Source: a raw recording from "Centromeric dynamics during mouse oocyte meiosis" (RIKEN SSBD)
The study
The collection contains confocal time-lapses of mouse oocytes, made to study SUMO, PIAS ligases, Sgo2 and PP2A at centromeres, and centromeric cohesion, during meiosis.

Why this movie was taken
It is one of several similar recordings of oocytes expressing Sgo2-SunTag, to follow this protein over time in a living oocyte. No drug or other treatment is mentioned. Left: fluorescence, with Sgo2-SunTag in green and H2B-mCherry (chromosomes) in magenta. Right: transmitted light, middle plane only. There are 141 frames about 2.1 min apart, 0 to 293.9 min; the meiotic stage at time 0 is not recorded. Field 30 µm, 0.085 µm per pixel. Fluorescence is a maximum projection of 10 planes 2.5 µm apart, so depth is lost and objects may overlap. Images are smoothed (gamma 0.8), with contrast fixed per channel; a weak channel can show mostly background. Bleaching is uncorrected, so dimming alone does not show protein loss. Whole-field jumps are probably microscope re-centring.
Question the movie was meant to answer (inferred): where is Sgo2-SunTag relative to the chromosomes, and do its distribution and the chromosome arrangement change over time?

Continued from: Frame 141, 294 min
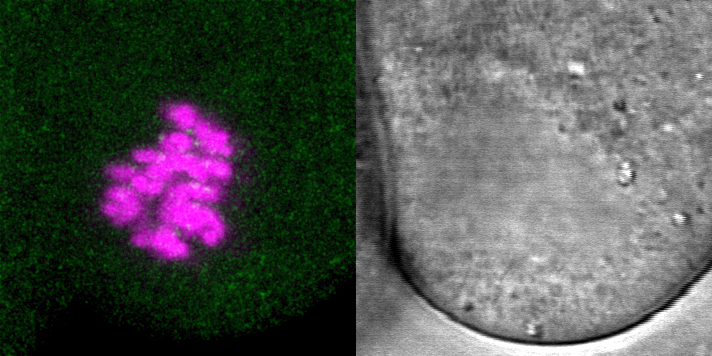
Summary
At 0 min the mouse oocyte held condensed chromosomes in a loose cluster, probably bivalents in prometaphase I, with Sgo2-SunTag foci mostly at chromosome edges and tips. They formed a narrower plate by 27 min, began to split at 31 min and formed two sets by 34 min, when separase presumably cut arm cohesin. In other work, Sgo2-PP2A protects centromeric cohesin so that sister chromatids stay joined (PMC12436617). Many foci were still present at 31 min, faded across the split and were undetectable from 36 min. The cortex bulged and furrowed at 36-40 min, consistent with first polar body formation. The outer compartment then kept growing, and a boundary separated the sets from about 60 min.

The tracked set, which moved out with the bulge, clustered by 59 min, then loosened at about 103-115 min without visible nuclear re-formation. Sgo2-SunTag foci returned convincingly from about 130 min as chromosomes rearranged in a prometaphase II-like state. A second, brighter set, most likely the sister, kept foci near central gaps. The tracked set aligned only incompletely, and neither set entered anaphase II while visible. The tracked set probably lies in an outsized polar body.

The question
The movie answers this well for timing, partly for position. Sgo2-SunTag lies as foci at chromosome edges and tips (0 min), and in the brighter set about three-quarters lie in the inner half of the chromatin (145-212 min). This fits centromeres, but no centromere marker confirms it. Both distribution and arrangement change: foci are steady until 21 min, vanish by 36 min, remain undetectable at 78 min and return by 130 min. Bleaching does not explain the loss: foci return here, and in a sibling recording they stayed bright for about 230 min before vanishing at anaphase I. Another sibling also lost them by about 20 min and regained them by about 126 min. In other work, most Sgo2 likewise leaves pericentromeric chromatin at meiosis I exit and is recruited again toward metaphase II (PMC12436617). Weak foci remain on the tracked set at 294 min, although depth and blur limit what their dimness means. Cohesion itself was not imaged.

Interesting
1. The two sets come to differ in Sgo2-SunTag. At 139-145 min the tracked set's weaker foci roughly match its weaker H2B-mCherry, but from 199 min they are weak relative to its chromatin, while the brighter set holds steady. The two products of division may differ in Sgo2 supply, loading or turnover. Confidence is moderate in the late difference, low in its cause, because the tracked set is also blurrier. Whole-cell tracking, with foci normalised to a centromere marker and H2B, would test it.

2. Foci of the brighter set repeatedly face chromatin-free gaps, yet one chromosome's focus rocks between its inner tip and its side (202-218 min). Central microtubules may hold centromeres inward without fixing them. Confidence is moderate for the orientation, low for the force. Live tubulin and kinetochore imaging with acute nocodazole would test it.

3. The tracked set's compartment grew from a small bulge at 38 min to about 30 µm, with a curved cortex of 15-17 µm radius late in the movie. Division may have been unusually equal, perhaps from poor spindle positioning. Two sibling recordings also show large outgrowths, so culture or imaging could contribute. Confidence is moderate for the large compartment, low for the cause. Full-volume membrane and spindle imaging from anaphase I would test it.

